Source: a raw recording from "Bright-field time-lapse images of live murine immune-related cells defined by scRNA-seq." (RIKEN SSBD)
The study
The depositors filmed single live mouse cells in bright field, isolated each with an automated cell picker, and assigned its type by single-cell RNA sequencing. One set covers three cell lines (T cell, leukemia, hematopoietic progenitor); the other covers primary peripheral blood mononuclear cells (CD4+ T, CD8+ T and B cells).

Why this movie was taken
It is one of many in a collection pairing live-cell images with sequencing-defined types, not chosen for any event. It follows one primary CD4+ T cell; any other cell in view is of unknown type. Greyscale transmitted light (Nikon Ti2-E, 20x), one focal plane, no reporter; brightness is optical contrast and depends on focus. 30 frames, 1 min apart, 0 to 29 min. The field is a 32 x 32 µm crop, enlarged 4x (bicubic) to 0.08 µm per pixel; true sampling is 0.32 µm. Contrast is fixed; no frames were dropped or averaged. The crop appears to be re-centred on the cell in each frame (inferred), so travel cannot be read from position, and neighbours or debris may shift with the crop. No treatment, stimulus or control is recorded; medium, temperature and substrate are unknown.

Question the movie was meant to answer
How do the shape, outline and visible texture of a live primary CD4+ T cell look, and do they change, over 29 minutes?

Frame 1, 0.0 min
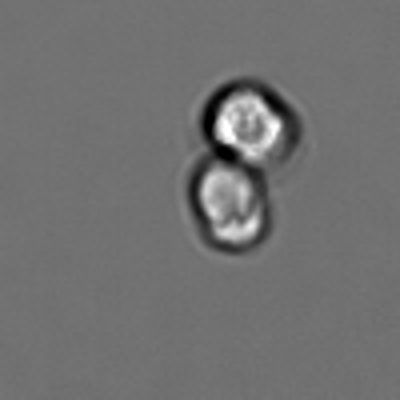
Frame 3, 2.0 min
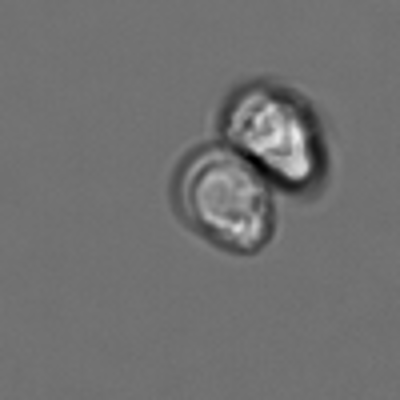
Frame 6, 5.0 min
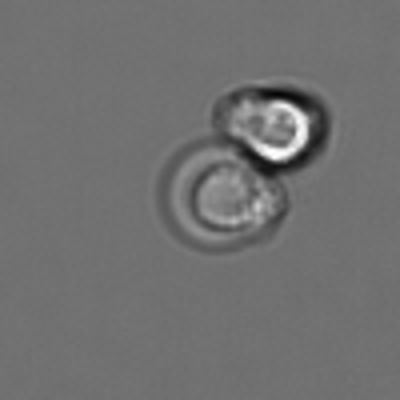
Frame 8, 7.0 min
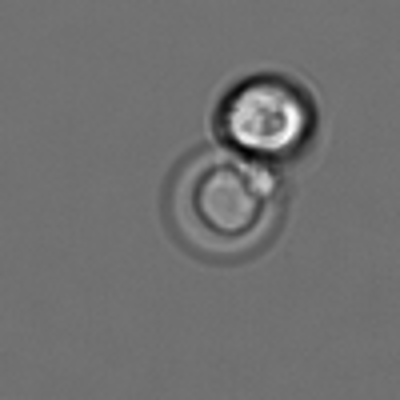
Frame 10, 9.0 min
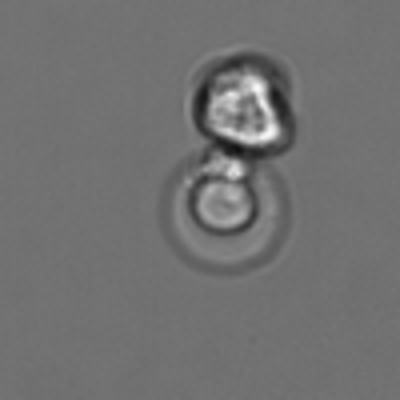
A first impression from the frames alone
Balloon grows as a circular arc, then stops growing and stays intact for over 20 minutes. Seen: the compact cell (about 6 by 8 µm at 0 min) lifts a smooth arc on one flank by 1-2 min, is nearly circular at about 10 µm by 7 min, then stays at about 10.5-11 µm to 29 min apart from a brief bulge at 22 min and a slight rim disturbance at 28 min. Over the same period the core's dark boundary does not swell and seems to shrink slightly, from roughly 5.5 to 4.5-5 µm. Inference: if both shapes are treated as solids of revolution and the shell as a sphere, volume rises about fourfold and smooth surface area about 2.5-fold. Established knowledge: lymphocytes hold spare membrane in folds and microvilli, and a bleb cut off from actin recovery can persist. A plateau without visible rupture could mark exhaustion of that reserve, or a new osmotic balance. A non-swelling core suggests that water enters the space under the membrane while the nucleus and organelles stay gathered. A flattened shell would lower the volume estimate greatly.

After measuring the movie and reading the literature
A probable T cell inflates into lasting balloon
In one of six movies, a mouse blood cell, probably the CD4+ T cell being followed, swelled in about ten minutes into a smooth circle 10 µm wide around a small off-centre core, then grew only very slowly for twenty minutes without visibly bursting; the cause and whether its membrane was sealed were not tested.

No test of membrane leakage, depth, actin or osmotic response could be run, and only one cell, in one of six movies, shows the event. What follows is about that cell.

The swelling is real. At 0 min the lower cell is compact, about 5.9 by 7.5 µm, and touches a motile neighbour. A smooth arc lifts from one flank by 1-2 min and becomes a nearly complete circle. The fitted diameter is 7.7 µm at 2 min, 9.5 at 7 and 9.9 at 10. The centre stays compact, with granules to one side. Background, frame differences and rim profile show no focus jump or repeated frame, and plateau diameter follows neither core brightness nor rim depth. Enlargement and re-centring cannot make a ring grow by 2 µm.

The word 'stops' needs correcting. Growth falls about twelvefold, from 0.30 µm/min at 3-8 min to 0.024 at 7-29 min. Slow creep is possible but not established: an exponential approach to 10.1 µm fits almost as well, and single values dip at 18-19 and 29 min. The final diameter is nearer 10.2 than 10.5-11 µm at the rim minimum. The outline survives to the last frame, with knobs at 10-15 min, a bulge at 22 and a disturbance at 28. An unbroken outline does not show a sealed membrane.

The best reading is oncosis-like ballooning. Halving of rim contrast during inflation, an unswollen core and a core that shifts within the rim fit. Flat spreading or a giant bleb on a living, moving cell are not excluded; the knobs and core movements, and successful RNA typing, favour the latter if anything. Fourfold volume and 2.5-fold area hold only for a sphere. What slows growth, what started it and the neighbour's role are untested. The cell is probably the followed CD4+ cell, though it sits about 2 µm off the frame centre.

None of five other movies shows it; one CD4+ cell blebs into lobes. One in six gives no rate.

The record does not mention it, and no paper was found. The nearest opened work is persistent ballooning without rupture in pyroptotic macrophages lacking NINJ1 or given glycine, with necroptotic SIGLEC12-deficient cells and silver-treated glioma cells close behind. Mouse T-cell blebs described elsewhere are about 3 µm and retract within a minute. Membrane reserves in Jurkat and other cells open by over 50%, less than a sphere would need here. What is left as new is a minute-by-minute curve of one such balloon in a probable primary T cell.

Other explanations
1. Flat, actin-rich spreading (about 12%). For: low-contrast margin, no z data. Against: rim circular to about 0.1 µm among inliers, no ruffles at this resolution, core shifts within it.
2. Large persistent bleb on a still-living, motile cell body (about 15%; differs from the best explanation in viability, not geometry). For: core and granules change shape and position, elongated at 17 min, textured extension at 18 and 22 min; RNA typing succeeded. Against: no retraction in over 20 min; the moving neighbour may push it.
3. Optical ring, focus, enlargement or re-centring artefact (under 2%). Against: ring off-centre from the core, diameter independent of rim depth and core brightness, absent from 5 of 5 other movies processed the same way.
4. Nuclear swelling or NET-like decondensation (under 3%). Against: central body does not swell.
Cause is a separate question: killing by the attached neighbour, damage from preparation or light, or spontaneous death cannot be separated. The neighbour touches the cell from the first frame, which does not show cause; its type is unknown.

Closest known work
NEAREST: PMC9754625 (opened by passages): pyroptotic mouse and human macrophages keep a ballooned membrane when NINJ1 is lost or glycine is present, with LDH retained although viability is lost. Same: persistent balloon without rupture. Differs: stimulated macrophages. Left as new: a minute-by-minute growth curve for one untreated (none recorded), probable primary CD4+ T cell.
PMC12779560 (opened): SIGLEC12-deficient necroptotic cells keep a 'bubble' shape instead of rupturing. Differs: induced, human lines.
PMC6733836 (opened): silver causes irreversible blebs in U251 cells with Ca and Na entry; single blebs reach about 200 µm² in 45 min (this balloon is about 80 µm² in projection) and nuclei take up trypan blue. Differs: glioma, larger, constant growth rate rather than deceleration.
PMC5459805 (opened): Ca-dependent ballooning of aggregated platelets. Differs: anucleate cells.
PMC7028084 (opened): blebs in Arp3-knockdown mouse CTLs, about 3 µm, expanding in 19 s and retracting in 32 s. Differs: small, transient.
PMC8371123 (opened): Ca opens membrane reserves in Jurkat and other cells, over 50% area gain; 20% in hypo-osmotic Jurkat cells. Differs: below the 2.5-fold inferred here; no balloon in the passages read. This gap speaks against, or at least does not support, a sphere fed by this reserve alone.
PMC3513597, PMC8293990 (abstract openings only): oncosis and pyroptosis background on swelling and blebbing.

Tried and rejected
Core size as firm evidence of shrinkage: rejected, its contrast changes several-fold and size rises again at 26-29 min. Dark-spot counts in the clear zone as proof of moving particles: rejected, many minima sit on diffraction rings or organelles. Lumen brightness and texture as a dilution readout: contaminated by core halo and rings. Circle fits at 0-1 min: lock on core or partial arcs, replaced by a ray trace. The diameter measure used on other movies includes halo and is only a test for sustained growth; it was not run as a positive control on the main movie, where the touching neighbour joins the component. One literature search was refused at the limit, so T-cell-specific ballooning was searched less thoroughly than intended.

